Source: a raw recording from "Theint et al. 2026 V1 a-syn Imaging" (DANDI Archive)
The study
Thy1-jRGECO1a mice were injected in primary visual cortex (V1) with alpha-synuclein pre-formed fibrils, which seed aggregates, or a control solution, then imaged awake through a cranial window over the following months, at rest and while viewing drifting gratings.

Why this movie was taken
It is one of many recordings made to compare neuronal activity between treatments and over time. This one is spontaneous activity before a black screen, 1 month after injection; the file does not say which injection. Two-photon imaging, single plane, upper layers of V1, head-fixed mouse. jRGECO1a brightens when neurons and their processes fire; it does not report aggregates. Left: fluorescence, fixed contrast. Right: same field, dF/F against each pixel's 30th percentile in the clip, black 0%, white +94%; faint flickering grain is photon noise. Pixels 1.1 µm. 150 frames over 0 to 59.6 s, each averaging 4 raw frames taken at 10 Hz (about 0.4 s per frame), so fast events are blurred; an excerpt of a 3000-frame recording. Frames were rigidly aligned and smoothed; motion in depth remains and bleaching is uncorrected. No stimulus events are given.

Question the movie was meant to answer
Which neurons and processes are active without patterned visual stimulation, how often, and how are their events distributed in space and time?

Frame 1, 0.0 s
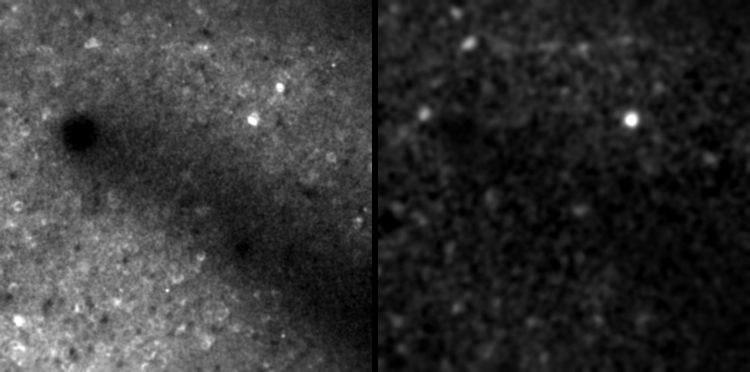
Excitatory neurons in the upper layers of V1 are resting in an awake mouse facing a black screen. Thy1 drives jRGECO1a mainly in pyramidal cells [PMC6181368], so somata appear as faint rings (sensor largely excluded from the nucleus) within a haze of dendrites and axons, the neuropil. The dark disk is probably a vessel running through the plane, and the broad dark band is probably the shadow of a vessel nearer the surface. Weak signal there means blocked light, not silent tissue.

When a neuron fires, calcium enters through voltage-gated channels and the sensor brightens, then decays with a half-time of about 0.11 to 0.18 s in Thy1-jRGECO1a lines [PMC6181368]. Without patterned input, firing comes from recurrent cortical drive, thalamic input and arousal. The experiment asks whether seeded alpha-synuclein alters this activity; this animal's treatment is not given.

At this moment activity is sparse. One soma beside the shadow is far above its own baseline, probably from a burst of spikes. Its equally bright neighbour is only modestly raised in dF/F, so most of that cell's brightness is resting fluorescence, from strong expression or raised resting calcium. A few other cells are modestly raised, and a faint beaded line, possibly a dendrite or axon, crosses the tissue above them. The neuropil shows no sign of a population-wide event.

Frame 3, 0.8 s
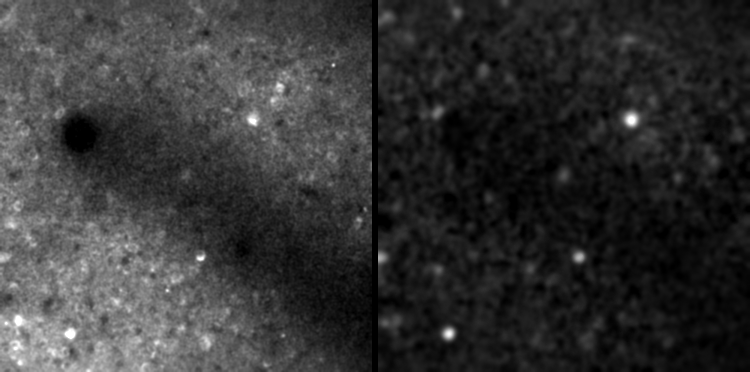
Different pyramidal cells are taking turns rather than firing as one population. Two somata on the far side of the vessel shadow from the first active cell switch on by 0.4 s. The one deeper in the tissue patch brightens further by 0.8 s and the one at the shadow's margin stays raised, so both probably fired several spikes. A third, cut by the field edge, is clearly up only at 0.8 s. These cells are far apart, with quiet neighbours between them, which suits sparse recurrent drive. Close timing alone does not show that they are connected.

The original active soma holds its high signal, probably through continued spiking, because other cells' signals fade within one or two frames: the raised cell near the beaded line, the line itself, and a brief flash by the shadow. The neuropil lifts slightly at 0.4 s and falls back, too little to call a network event.

The bright neighbour dims back to its dF/F baseline. The tissue around it keeps the same fine structure, so its calcium probably fell after weak firing, on top of a resting fluorescence that remains high.

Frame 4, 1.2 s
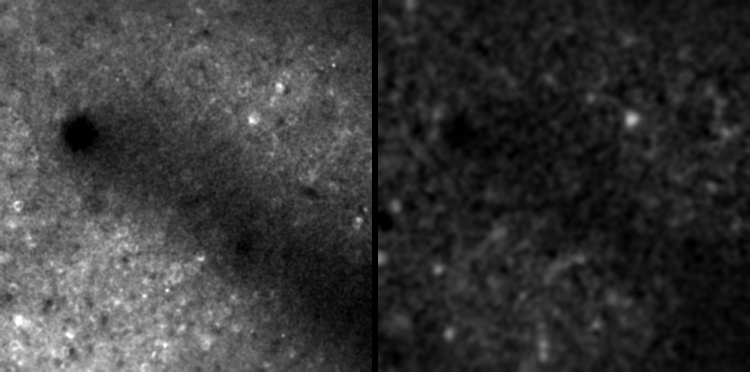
The somata that fired together a moment ago are now dropping out, while the neuropil lifts by a few percent and thin processes stand out within it. Of the two cells across the vessel shadow, the deeper one falls to little more than half of its peak and the one at the margin is no longer a round spot. A curved line of raised signal runs into the tissue from that cell's position, possibly one of its dendrites or a string of smaller structures. The original soma is dimmer but still raised, and a fine line arcs from it to a small spot, possibly its own neurite. Other short streaks appear farther off.

Calcium clearance explains the somatic dimming once spiking stops. The tissue's fine structure and its small non-flickering bright puncta are unchanged, and the original cell's neighbour stays at its resting level, so a shift of the whole plane is unlikely. The streaks therefore fit activity in dendrites and axons during the neuropil rise. Each lasts one frame, however, so none can be assigned to a particular neuron.

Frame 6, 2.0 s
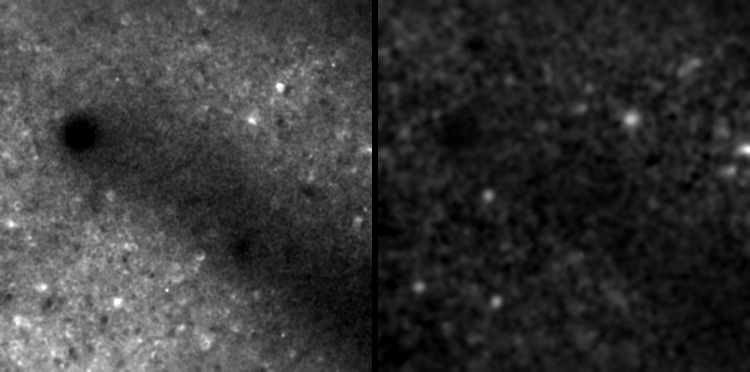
After a brief lull, a new set of pyramidal cells becomes active. At 1.6 s the neuropil signal falls by about 8% across nearly the whole field, leaving only a few weak spots, and the curved process and other streaks are gone. The plane itself holds still: small static puncta keep their brightness and the fine texture matches the frames around it. A field-wide pause in firing of the dendrites and axons is therefore the best reading, and this sensor decays fast enough to show a pause within one frame. Coherent neuropil fluctuations over at least 200 µm are known in mouse V1 [PMC5519560].

By 2.0 s three well-separated somata beyond the vessel shadow stand out, each compact and round amid quiet neighbours, so each probably fired a short burst. They are not the cells raised at 1.2 s, which supports sparse turn-taking. The strongest signal is a structure cut by the far field edge, so its identity is uncertain.

The original soma sinks to roughly a fifth of its earlier rise at 1.6 s, together with the neuropil, then rises again with it, so its firing is better read as repeated bursts than as one continuous discharge.

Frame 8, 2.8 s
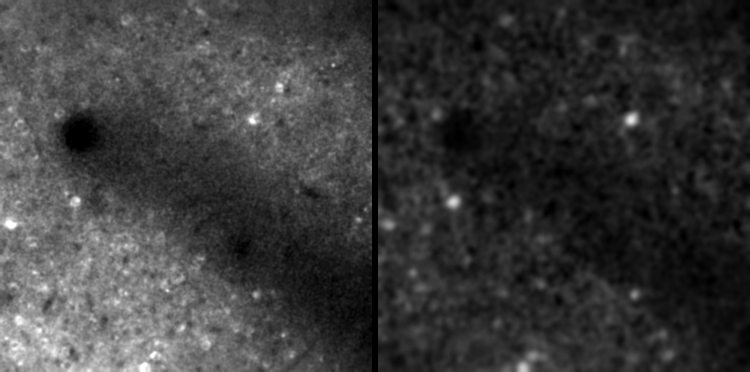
The pyramidal cells hand activity on again, but each keeps its own time course. Of the three somata raised at 2.0 s, the two nearer the vessel end of the patch brighten further by 2.4 s, one of them strongly, so their firing probably continued, while the third is already fading. By 2.8 s two are at baseline and the strongest keeps only a remnant. A different soma, near the shadow margin below the vessel, is now bright, with weaker rises at the field edges. A small soma along the far part of the margin, already faintly up at 2.4 s, persists.

The original soma peaks at 2.4 s and stays high while remaining compact, which favours a renewed burst. Neuropil fluorescence has also climbed, about 10% above its low at 1.6 s, so shared input is probably rising across the field. Only a few somata turn that input into bursts.

The strongest cell loses most of its signal within one frame. With a sensor half-decay well under half a second, clearance after the last spikes is enough to explain this, and the tissue's fine structure gives no sign of a depth shift.

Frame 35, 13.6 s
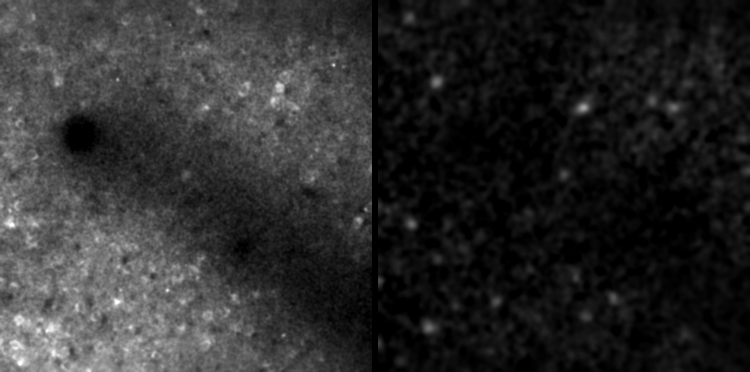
The pyramidal cells pass through a busy spell and then quieten. From 3.2 to 5.6 s, in several separate waves, about ten to twelve scattered somata are up at once, most of them in the patch below the shadow. The original soma fires a third burst over 4.8 to 5.6 s, and a cell across the shadow is raised for much of 3.6 to 8.4 s. By 13.6 s firing is sparse again. The original soma and the one below the vessel are at baseline, so neither was in a permanent high-calcium state. The original cell's neighbour remains bright with little dF/F, which again points to high resting fluorescence.

Activity keeps changing hands. The margin soma seen at 0.4 to 0.8 s is strongly active from about 9 to 10.8 s, mostly while the neuropil is low, and is weaker by 11.2 s. Another at the far field edge stands out at 12.0 s and persists at 12.4 s, and another near the opposite edge peaks at 12.8 s. The strongest signal now, across the shadow, is elongated, with a faint line leading from it, possibly a dendrite.

The haze is about 10% dimmer than at 2.8 s, more than the few percent that bleaching would remove, so neuropil firing has probably fallen. A slight lift at 11.6 s did not become a population event.

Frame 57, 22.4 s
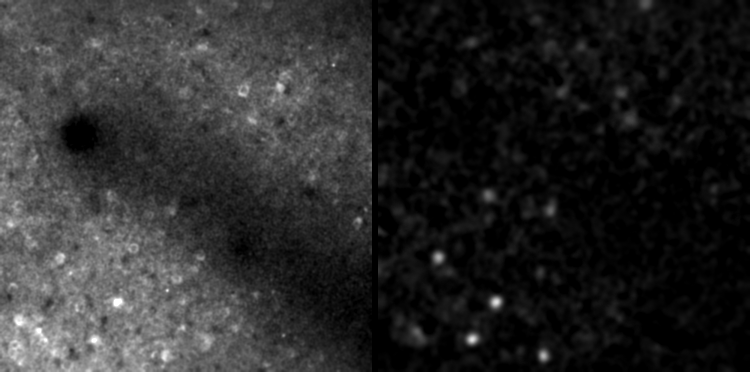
Pyramidal cells in the patch below the vessel shadow become active close together, a denser cluster of events than the scattered activity at 13.6 s. Before it, firing was sparse and dominated by the same margin soma as before, which burst again at 14.8 to 15.2 s and 18.4 to 18.8 s against a dim neuropil. The patch's neuropil then rises over 20.8 to 21.6 s, ahead of the tissue across the shadow, and several separate somata are up by 21.6 s. One at the shadow margin builds from 21.2 s to a peak at 22.0 s and fades by 22.4 s, while cells deeper in the patch come up at 22.0 s and stay bright. Across the shadow, two cells near the far edge are up at 21.2 to 21.6 s and then fade. Shared recurrent or arousal-related input probably raised their firing together, but most neighbours stay dark, so recruitment is partial and strongest in the patch.

The brightest cell now was weakly up at 13.6 s and clearly up at 20.0 s, so turn-taking includes repeat events in the same neuron. It falls at 20.4 s during a field-wide drop in neuropil. The tissue's fine structure holds steady through that drop, so the cell probably paused and then burst again.

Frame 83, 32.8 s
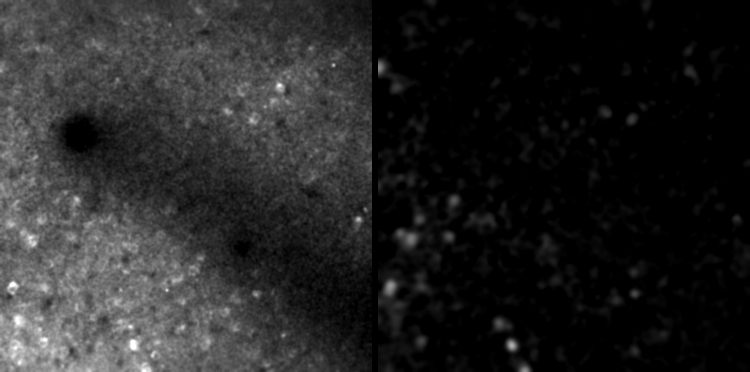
Pyramidal cells swing between deep lulls and broad but incomplete recruitment. At 23.6 s almost the whole field is quiet; over 24.0 to 24.8 s the neuropil rebounds and about a dozen scattered somata rise. Another lull follows at 28.8 to 29.6 s, yet the margin soma fires strongly through it, so single cells can be active while the surrounding neuropil is low.

From 30.0 s the field fills in again, with the neuropil lifting on both sides of the shadow to a peak at 32.0 s and about a dozen somata up. The original soma and the soma below the vessel, about 210 µm apart, rise together at 30.0 s, sag, and rise together again at 31.6 s, suggesting shared recurrent or arousal-related drive. A cell at the near tissue edge stays raised from 30.0 s until after 32.4 s, more like sustained firing. Both paired somata fade over 32.4 to 32.8 s, slower than the sensor alone would, so their firing probably tapers.

This is also where the plane really moves: from about 30.4 to 32.4 s the fine texture changes and the small static puncta dim. Some cells may thus have entered or left focus, and the size of this rise is less secure than the rebound at 24 s.

The cells bright at 22.4 s are no longer prominent.

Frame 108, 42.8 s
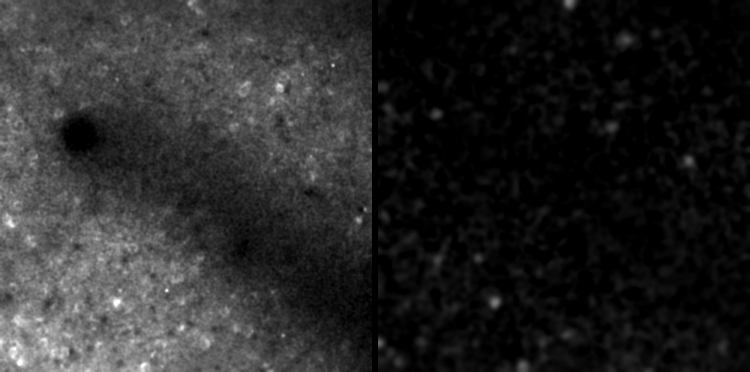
The pyramidal cells in the patch below the shadow go through the widest recruitment so far before returning to sparse, brief firing. Over 34.8 to 35.6 s, with the neuropil raised on both sides, about a dozen or more separate somata are up at once, most of them in that patch, and by 36.0 s nearly all have faded. A second, smaller rise at 37.2 to 38.0 s again includes the original soma and the soma below the vessel together. Most neighbours stay dark each time, so recruitment is broad but partial.

By 40 s the field is quiet. Two somata across the shadow give the clearest late event, jumping from baseline at 40.8 s to strong signals at 41.2 s, weaker in place at 41.6 s and essentially gone by 42.0 s. A steadily bright cell beside one of them is unchanged, so brief bursts followed by calcium clearance explain this. Their shared onset may reflect common input, but one coincidence does not show it.

Activity then passes to the patch, where one soma is up at 42.0 to 42.4 s and another peaks at 42.4 s and is fading now. A cell toward the opposite edge stays modestly raised over 42.0 to 42.8 s.

A soma near the field edge, bright at 32.8 s, shows separate raised periods at about 35, 37.6 and 39.6 to 40.8 s and is at baseline by 41.2 s, so it burst repeatedly rather than staying high.

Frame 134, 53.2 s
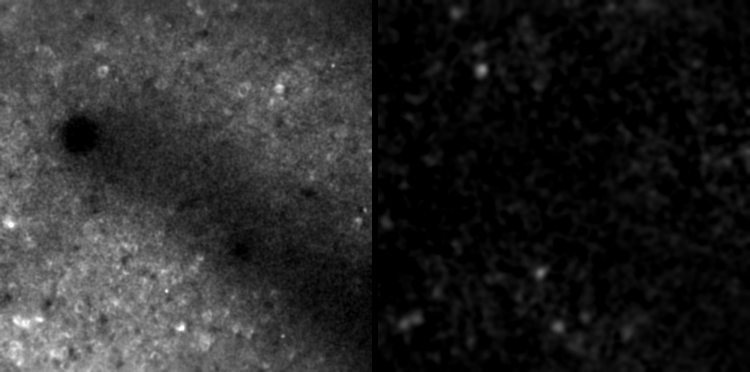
The pyramidal cells in the patch below the vessel shadow go through another local cluster of activity, now largely over. Earlier in this interval one soma in the patch flashed strongly at 44.0 s, the margin soma burst alone over 45.2 to 46.0 s while the neuropil was low, and five separate somata of the patch rose together at 47.6 s. The soma that peaked at 42.4 s is active again at 50.4 s, so it is a repeat participant. As it fades, the patch's neuropil lifts over 50.8 to 51.2 s and the soma that flashed at 44.0 s becomes intense. A third leads at 51.6 s, and a fourth joins it at 52.0 s, both very bright by 52.4 s. These staggered peaks suggest a shared rise in recurrent or arousal-related drive, with each cell bursting at its own time; they do not show spread from cell to cell.

The last two decline over 52.8 to 53.2 s, one of them more slowly than the sensor's own decay, so its firing probably tapers off. A soma across the shadow peaks at 52.8 s and still glows. Most neighbours stay dark, so recruitment is partial, as at 22.4 s. The neuropil dips at 51.6 s, recovers by 52.4 s and falls again at 53.2 s. The fine texture does not change, so these are probably real pauses in its firing.

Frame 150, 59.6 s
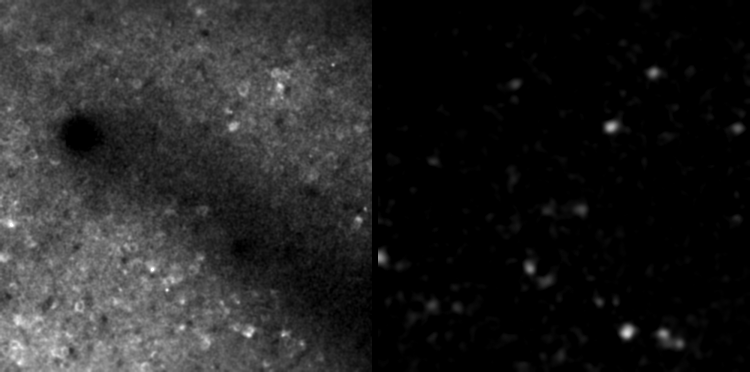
The pyramidal cells end the clip as they began, in sparse turn-taking with some repeat bursts, after one more broad rise. From a lull at 54.0 s the neuropil climbs over both sides of the shadow to a peak at 55.2 to 55.6 s, among the strongest of the minute, and eight or nine scattered somata rise with it.

At 56.8 s two separated somata in the patch below the shadow are active: the one near the field edge, a participant in the 51 to 52.8 s cluster, is intense and already falling by 57.2 s, while the one deeper in the patch peaks then. Both are faint by 57.6 s, as calcium clearance would produce, while the neuropil also dips. The edge soma returns at 58.8 s and keeps rising through 59.6 s, another burst about two seconds after the last.

By 59.6 s several more cells join on both sides of the shadow. One across it was already up at 59.2 s, which supports real firing; others appear in a single frame, so they are less certain. The neuropil is near baseline, so this is not a population event. One minute from one animal of undisclosed treatment cannot show an alpha-synuclein effect.

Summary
Pyramidal neurons in V1 fire spontaneously through recurrent, thalamic and arousal-related drive. Calcium enters with the spikes and is then cleared, so jRGECO1a reports brief bursts; its half-decay is about 0.11 to 0.18 s in Thy1 lines [PMC6181368]. Throughout the minute activity was sparse and changed hands among separated somata, while most neighbours stayed quiet. One soma beside the vessel shadow dominated the start, with bursts at about 0 to 1.2, 2.0 to 3.2 and 4.8 to 6.0 s, then stayed mostly low until 30 to 32 s and 37.6 s. A second, at the shadow margin, was the most persistent, with strong bursts near 10, 15, 18.5, 29 and 45.5 s. Neuropil fluorescence rose and fell by about 10% across the field within a second or so, and more somata were active when it was high. Recruitment widened repeatedly: at 3 to 6, near 22, 24 to 25, 30 to 32, 35 (the widest), 37.5, 50.4 to 52.8 and 55.5 s, each time partial and over within seconds. Static puncta keep their brightness during the field-wide dips, so the dips are mostly quiet neuropil, not defocus. Real movement of the plane is clear at about 30.4 to 32.4 s. Neuropil was brightest in the first ten seconds; bleaching of a few percent explains only part of the later dimming.

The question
The movie answers this partly. Active somata lie on both sides of the shadow, usually several at a time and up to a dozen or more at 35.2 s. Their events typically last 0.4 to 1.2 s, with a few sustained for about 3 s. Many tracked cells appear once to three times in the minute, while a few recur ten times or more. Events are spatially scattered: correlation between somata averages near zero and does not depend on distance from 25 to 450 µm. They cluster loosely in time with the neuropil rises, without clear spread. Processes are poorly resolved, and the beaded line at 0.0 s and streaks at 1.2 s cannot be assigned to cells. Firm event rates need the full recording. An alpha-synuclein effect cannot be judged here.

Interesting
1. The original soma's three early bursts each begin with a neuropil rise and end with a dip, each weaker than the last. A soma about 210 µm away, below the vessel, joins it at 2.8, 4.8, 30.0, 31.6 and 37.6 s. This could reflect slow shared drive with adaptation. Confidence is low to moderate, because the pair was picked after the fact and the plane moved near 31 s. Testing: correlate this pair through the full recording, with pupil and running measured.

2. The margin soma does the opposite: most of its strong bursts fall when the neuropil is low, even at 29.6 s, one of the deepest lulls. It may receive different input or be suppressed when its neighbours are driven. Confidence is moderate for the timing, low for the cause. Testing: relate its firing to population rate and arousal over the full recording.

3. The original cell's neighbour stays bright throughout with only small transients, clearest at 0.0, 2.0 and 50.8 s. It may have high resting calcium, strong expression or early ill health. Several tiny puncta also persist without flickering; they may be jRGECO1a in lysosomes, documented for this sensor and for Thy1 lines [PMC4846379, PMC6181368], or autofluorescent lipofuscin. The sensor does not report aggregates. Testing: follow the cell for weeks, and use spectral imaging and LAMP1 staining for the puncta.

